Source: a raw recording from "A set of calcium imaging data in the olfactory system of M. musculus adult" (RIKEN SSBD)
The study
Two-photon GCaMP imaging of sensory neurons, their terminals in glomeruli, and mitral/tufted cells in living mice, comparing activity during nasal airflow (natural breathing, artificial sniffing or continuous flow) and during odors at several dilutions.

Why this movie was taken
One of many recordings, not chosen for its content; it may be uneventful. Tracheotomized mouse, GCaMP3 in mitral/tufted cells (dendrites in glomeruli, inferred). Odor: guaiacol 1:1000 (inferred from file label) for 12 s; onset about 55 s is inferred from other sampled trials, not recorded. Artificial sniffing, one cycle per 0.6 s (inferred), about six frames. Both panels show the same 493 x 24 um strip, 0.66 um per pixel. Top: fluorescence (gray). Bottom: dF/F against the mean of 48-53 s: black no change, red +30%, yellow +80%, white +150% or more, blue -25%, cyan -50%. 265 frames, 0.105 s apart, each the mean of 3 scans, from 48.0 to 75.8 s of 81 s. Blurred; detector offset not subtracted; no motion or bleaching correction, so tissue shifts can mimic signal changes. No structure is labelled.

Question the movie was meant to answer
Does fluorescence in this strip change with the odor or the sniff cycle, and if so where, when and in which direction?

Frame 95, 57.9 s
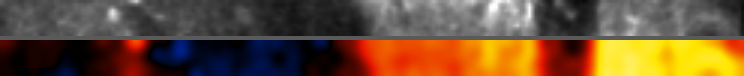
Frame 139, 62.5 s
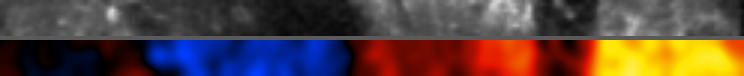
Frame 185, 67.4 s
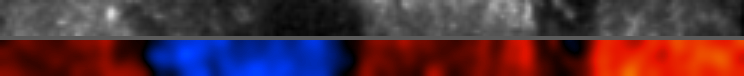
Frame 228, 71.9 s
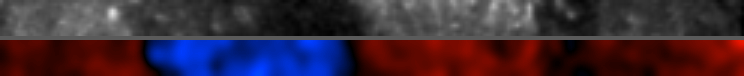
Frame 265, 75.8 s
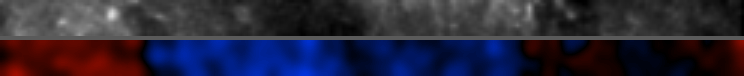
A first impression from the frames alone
Excited glomerular tufts turn suppressed, lose their airflow rhythm, and dip deepest after the odor ends. Seen: the stretch peaks near +70% at 55.5 s and crosses its pre-odor mean near 57.7 s. It sinks to about -16% by 62.5 s and -18 to -19% from 67.4 to 71.9 s, with almost no 0.6 s ripple, while the adjacent stretch keeps pulsing. Rhythm and level begin to return together near 73 s. Suppression is no weaker for at least 4 s after the far end steps down. Inference: inhibition tracking the far-end response fits poorly. Depressed or desensitized sensory input, which would remove odor and airflow drive together, fits better. Calcium-dependent potassium currents, long-lasting local inhibition or odor lingering in the mucus are alternatives. A level below the old trough suggests that some resting calcium also depended on ongoing input.

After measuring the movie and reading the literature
Odor leaves one glomerulus silent for seconds
In all four trials of one imaging field, one smell-processing unit in a mouse's brain lit up briefly to guaiacol, then dimmed below its resting level and lost its airflow rhythm, and began to regain both only 3.6-6.5 seconds after the odor apparently ended, while its neighbour kept pulsing.

What could not be tested comes first: with only mitral/tufted dendrites imaged, and no blank trials, sensory-terminal signals or stimulus record, the cause of this suppression is untested.

Glomeruli of the olfactory bulb can be driven by airflow alone. Here the first stretch (G1) and its neighbour (G2) both pulse every 0.6 s, by about 11%, before odor.

The observation holds in 4 of 4 trials of this one field. Guaiacol drives G1 to 71-93%; within 2.6-4.1 s its mean falls below the pre-odor level. After the far end steps down near 67-68 s, taken as odor end, its ripple is at noise (0.1-0.3%) while G2 keeps pulsing. Rhythm restarts 3.6-6.5 s later; full recovery is seen in 2 of 4 trials, with overshoot in one.

Two parts need trimming. The extra dip after odor is -2.3 to -6.2 points in the pixels, but subtracting the signal of the dark gap leaves -0.2 to -3.0, or nothing consistent if subtracted one for one. Stray light from brighter neighbours could make much of it. And the rhythm is not merely lost: from the first seconds of odor it sits 142-169 degrees from its earlier phase in 4 of 4 trials, then fades.

Averaging three scans, a 4 um blur and a 24 um strip could soften or mix signals and hide faster events, but cannot remove a rhythm from one stretch and leave it in the next. Motion and bleaching do not fit.

Level and rhythm recover along one line (r 0.93-0.99; 0.96-0.98 for separate cycles). It leads back to the pre-odor state in two trials and falls short in the two with incomplete recovery. The low level can thus be the indicator's floor once pulses stop; a separate loss of resting calcium is not required.

Inhibition from the far end fits poorly: when that end falls, G1 does not recover, although the near end rises in 4 of 4 trials and G2 in 3 of 4. Adapted sensory neurons are likeliest, resting on literature: prolonged odor lowers glomerular responses while nerve shocks still work (PMC4585128), and suppressed output often accompanies reduced glutamate (PMC8059884). Lasting inhibition within G1 remains possible. Recovery slows as the far-end residual grows, but four ordered trials cannot separate lingering odor from cumulative adaptation.

Nearest opened paper: PMC8059884. Excitation followed by suppression is known; an airflow rhythm silenced for seconds beyond the odor was not found in the passages read. The likely source paper could not be read and may show it.

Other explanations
(1) Lateral inhibition following the far-end response. For: other glomeruli are strongly active during suppression. Against: when the far end falls about 45 points, G1 does not recover (raw -2.3 to -6.2; gap-subtracted at most +1.0, trial 22), while the near end rises 4 of 4 and G2 3 of 4. As sole cause ~8%. (2) Long-lasting local inhibition, presynaptic GABA-B/D2 depression, or calcium-activated potassium current in G1. For: seconds-long, glomerulus-specific, could erase rhythm. Against: G2 is excited as much or more in 3 of 4 trials (86/91/99/103% vs 93/74/71/71%; lower in trial 21) and keeps pulsing. Not excluded, untested. ~28%. (3) Odor lingering in mucus, keeping receptors desensitized, blocked or antagonized; a form of the sensory explanation. For: recovery delay 3.6/5.1/6.2/6.5 s tracks the far-end residual 1.7/6.4/10.1/16.7% (r=0.93, n=4). Against: trial order explains it equally (cumulative adaptation). As what holds the late silence ~35%. (4) Motion, focus, bleaching, display or averaging as cause of the suppression. Against; ~2%. Stray light as cause of most of the extra post-odor dip: ~50%. (5) Sniff pump failing. Against: G2 and near end keep the 0.6 s rhythm; <1%.

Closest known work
NEAREST OPENED: PMC8059884 (passages). Glutamate and mitral/tufted calcium in the same glomeruli; biphasic excited-then-suppressed glutamate responses in 3.5% (26/748) of glomerulus-odor pairs; overt suppression often accompanied by glutamate below baseline, with sensory adaptation one suggested cause. But in anesthetized mice suppressed calcium was more frequent than suppressed glutamate, so a bulb contribution stays open. LEFT AS NEW: loss of the ongoing airflow rhythm outlasting the odor by 3.6-6.5 s, with level and rhythm recovering along one line, in one stretch. Not found in the passages read; those used 2-4 s odors. PMC4585128 (opened, passages): 30 s odor reduces later glomerular responses while nerve-shock responses survive, so adaptation is peripheral; it tested odor responses, not the airflow rhythm. PMC13116878 (opened, passages): basal glomerular calcium depends partly on airflow; no odor aftereffect in passages read. PMC7378796 (opened, passages): sensory and mitral/tufted signals lock to sniffing. PMC7335155 (opened, passages): odor antagonism in sensory neurons; no post-odor silence in passages read. PMC3610170 (opened, passages): apparent off responses from sniff bursts in awake mice, unlikely under steady artificial sniffing. PMC4219419, PMC8127944, PMC6581506 (keyword search only): nothing matching. Lecoq 2009 and Inagaki 2020: citations only, not opened.

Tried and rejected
Lateral inhibition mirroring the far end: rejected as sole cause (no release at the step). Separate resting-calcium drop: not required, not excluded. Odor-time ripple as stray light: it survives gap subtraction (1.6-3.5% at 162-166 degrees in three trials and 159 in trial 23, display-scaled). A fixed instantaneous mix of neighbours fits it within the odor (R2 0.64-0.83), which counts against my reading, but that mix needs a negative G2 weight and predicts 1.4-2.4% ripple after odor where 0.4-0.5% is seen; light from unseen glomeruli is not excluded. My earlier argument that the dip at odor end unmasks the floor is weakened: subtraction leaves -3.0 to -0.2, or -1.8 to +1.0. 'Silenced in inhalation, firing in exhalation': dropped, since no sniff trace exists and the inversion is present from the first odor cycles. 'Suppression scales with initial excitation': not supported; the largest peak (trial 21) has the slowest decline, shallowest floor and earliest recovery, n=4, order-confounded. Motion and bleaching: rejected.

